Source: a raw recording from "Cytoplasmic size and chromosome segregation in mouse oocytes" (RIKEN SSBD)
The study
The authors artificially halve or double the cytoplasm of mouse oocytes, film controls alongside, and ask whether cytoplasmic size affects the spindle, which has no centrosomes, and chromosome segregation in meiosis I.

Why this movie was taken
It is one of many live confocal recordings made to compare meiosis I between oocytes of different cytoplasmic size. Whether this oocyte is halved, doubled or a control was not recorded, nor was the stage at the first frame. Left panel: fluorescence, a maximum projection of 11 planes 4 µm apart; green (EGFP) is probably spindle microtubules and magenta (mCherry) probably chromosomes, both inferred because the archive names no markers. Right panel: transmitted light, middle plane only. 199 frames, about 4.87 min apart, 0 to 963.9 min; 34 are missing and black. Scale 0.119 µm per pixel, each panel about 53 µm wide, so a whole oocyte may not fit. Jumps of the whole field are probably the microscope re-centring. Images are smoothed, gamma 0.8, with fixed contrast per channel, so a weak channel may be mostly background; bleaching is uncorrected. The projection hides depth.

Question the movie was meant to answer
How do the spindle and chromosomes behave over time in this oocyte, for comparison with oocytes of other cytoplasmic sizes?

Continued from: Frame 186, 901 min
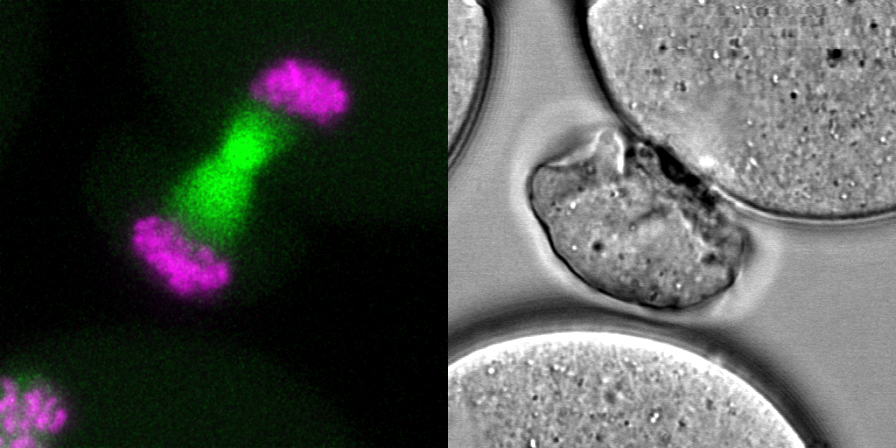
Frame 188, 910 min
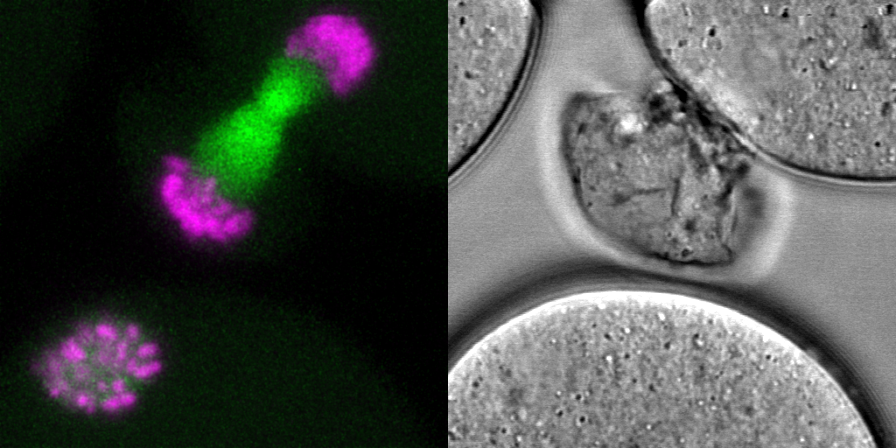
The oocyte keeps its late-anaphase spindle at nearly constant length while the polar-body cortex goes on reshaping. The homologue sets stay about 24–25 µm apart. The microtubule midzone is still a continuous hourglass with a waist about 4–5 µm wide. Furrow closure is therefore slow, and the polar body is not yet sealed. Spindle and division boundary turned together by about 5°, consistent with rolling.

Both sets have curved from bars into caps, their edges trailing toward the midzone. Outer chromosome arms may be lagging behind their kinetochores, but tilt could give the same shape.

At 905 min the polar body's distal surface was dented and a finger-like protrusion stood at its shoulder; by 910 min both were gone and new creases crossed its face. Unstable actomyosin contraction probably drives this, although part of the polar body is now out of focus.

A neighbouring oocyte, now in view, still shows a disc of separate chromosomes, probably a metaphase plate seen near end-on. Its earlier history is out of view, so whether this is metaphase I or II cannot be told from the disc alone.

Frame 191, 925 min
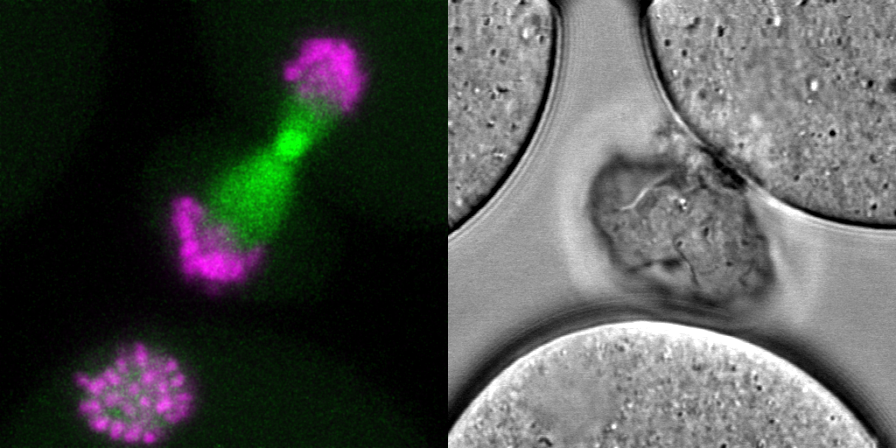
The oocyte has advanced cytokinesis over these 15 minutes: its spindle midzone has pinched into a distinct compact core, while the homologue sets stay about 24–25 µm apart. The waist still measured about 3.5–5 µm at 915 min but only about 3–3.5 µm at 925 min, and the probable microtubule marker is now brightest there. Contractile-ring closure is probably packing antiparallel microtubules toward a midbody. The bundle remains continuous, so the polar body is not yet sealed.

The oocyte half has narrowed and dimmed while the polar-body half stays broad, and the core lies about 10 µm from the oocyte set but 15 µm from the polar-body set. Furrowing therefore cuts the central spindle off-centre, so local cortical geometry probably helps set its position.

Both sets have become deeper cups opening toward the midzone, which supports outer arms trailing over mere tilt.

The polar body rounded by 915 min and creased again by 925 min, partly blurred by focus. The neighbouring oocyte's chromosomes remain together in a disc, so it has not entered anaphase.

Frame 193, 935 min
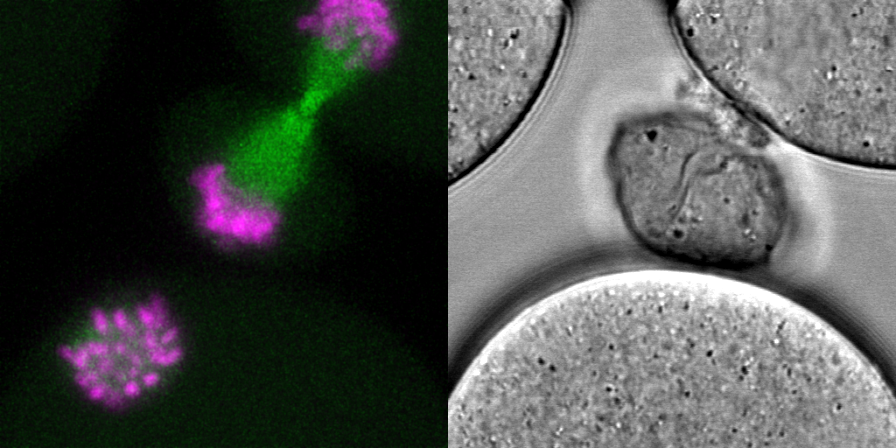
The oocyte has carried cytokinesis further, squeezing its central spindle to its narrowest waist yet, about 2–2.5 µm, down from about 3–3.5 µm at 925 min. Meanwhile the homologue sets have crept apart, from about 24 µm at 915 min to about 26 µm at 930–935 min, so slow elongation, or a flatter view of the spindle, accompanies closure. The probable microtubule marker has lost its bright core at the waist but still runs through it, so the polar body is not demonstrably sealed. Fewer bundled microtubules in a thinner neck could explain the dimming, as could a change in depth. The waist remains closer to the oocyte set, confirming off-centre closure. The oocyte set has also begun to open, with gaps between its chromosomes, whereas the polar-body set is still compact.

The polar body became smooth-edged and rounder by 930 min and has stayed so, though persistent internal creases suggest that its cortex is still folded. A pale gap beside granular material now lies along its junction with the oocyte, possibly a widening cleft, although the focus has changed.

The neighbouring oocyte's chromosomes look more elongated, probably through plate tilting, but no sets have separated.

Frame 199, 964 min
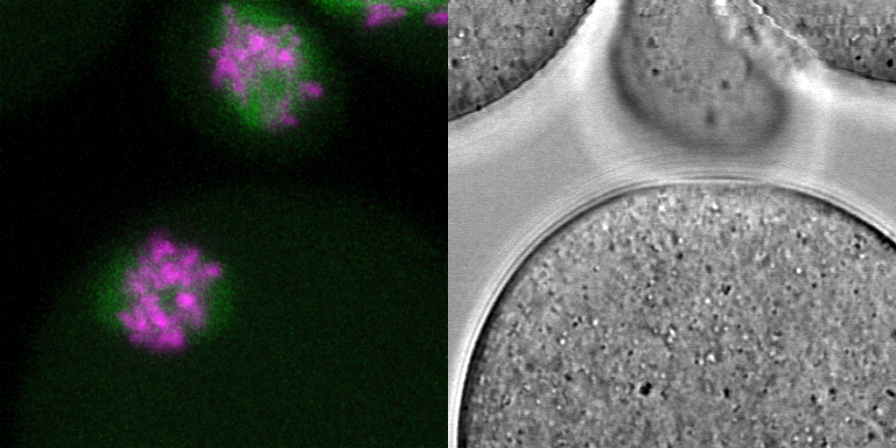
The oocyte has probably finished meiosis I: its spindle midzone has come apart, and both homologue sets now seem to be building new microtubule arrays. The neck remained thin at 940 min but was barely detectable by 944 min, as the polar-body microtubules withdrew toward their chromosomes. By 959 min no microtubule link was visible, and the polar body had become smooth and rounded, its creases gone. Cytokinesis is therefore probably complete, although abscission itself cannot be confirmed.

The polar-body chromosomes have changed from a compact cup at 940 min to an irregular bar, about 11 by 5 µm, embedded in microtubules at 959 min, and to a broad group about 14 µm across at 964 min. Such a change within five minutes is probably largely the array turning to show its other face, although some chromosomes at the rim look truly separate. The oocyte set, now mostly out of view, also lies against a strong microtubule mass near the cortex. This resembles prometaphase II: in other mouse oocytes, Cdk1 activity rises again without DNA replication, and chromosomes rebuild a spindle. No poles are resolved.

The neighbouring oocyte's chromosomes remain together between microtubule flanks, so it has still not entered anaphase.

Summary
A mouse oocyte must halve its chromosomes without centrosomes and keep nearly all its cytoplasm. This one began in prophase I with its nucleus off-centre; the envelope probably broke down around 25–40 min. Microtubules surrounded the condensed chromatin by 83 min, and bivalents were pushed outward around an 18 µm microtubule ball by 122 min, as the array moved to the oocyte's centre. They probably formed a belt by about 250 min, moved inward after 268 min, and lay across a bipolar spindle by 433 min. The array left the centre from about 229 min, going from 27 to about 15 µm from the cortex by 290 min, and came within 10–11 µm by 540 min, lying along it. Metaphase lasted until 828–832 min, when homologues parted, presumably through separase cleaving arm cohesin. The sets reached 18–19 µm apart by 847 min, with some chromatin lagging between them. Two cortical lobes formed; by 857 min one had retracted, the spindle had turned, and the other lobe was becoming the polar body. The midzone narrowed from 876 min, and no microtubule link remained by 959 min. New microtubule arrays suggest prometaphase II at 964 min.

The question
The movie answers this partly. Assembly, alignment and segregation in this oocyte are clear: a side-on plate of about 14–15 by 5 µm spans a 23–24 µm spindle at 652–828 min, and anaphase runs from 832 to 847 min. Anaphase began roughly 13 hours after probable envelope breakdown, against 7–9 hours in one published series (PMC6168559) and about 7.5 hours in another oocyte of this set. Midzone chromatin, by 857 min about one chromosome's worth beside the oocyte set, lagged until about 862 min and then joined that set; chromosome counts, hence accuracy, are unresolved. Any size effect remains unanswered: cytoplasmic treatment is unknown, and the diameter of about 60 µm, though small for a mouse oocyte, nearly matches that faster oocyte at about 61 µm, so size alone does not explain the delay.

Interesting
First, both homologue sets entered cortical lobes at 847 min before one lobe retracted. In anaphase II, furrow ingression and the pull of polarized cortex on both sets make a parallel spindle unstable, and it rotates in a direction that is not predetermined (PMC8448345). The same may happen here in meiosis I. The lobes are clear, the cause uncertain. Imaging F-actin and myosin, with local Ran, RhoA or myosin inhibition, would test this.

Second, chromatin lagged in the midzone from 837 to about 862 min, first as strips joining the sets, then as a tail and rod, then as a compact body that joined the oocyte set; a tail there at 881–886 min may be the same material. It may be a homologue pair that separated late, perhaps linked to late anaphase. I am confident of the lagging chromatin, less of its identity. Kinetochore tracking, cohesin or topoisomerase II perturbation, and chromosome counts in the egg would help.

Third, the polar-body chromosomes lay among new microtubules as a bar at 959 min and a broad group at 964 min. The polar body may share enough cytoplasm and Cdk1 activity to attempt a second spindle; in other recordings of this set, polar-body chromosomes also sit in spindle-like arrays. The array is convincing, a functional spindle only possible. Longer filming with a Cdk1 sensor, across polar bodies of different volume, would test this.

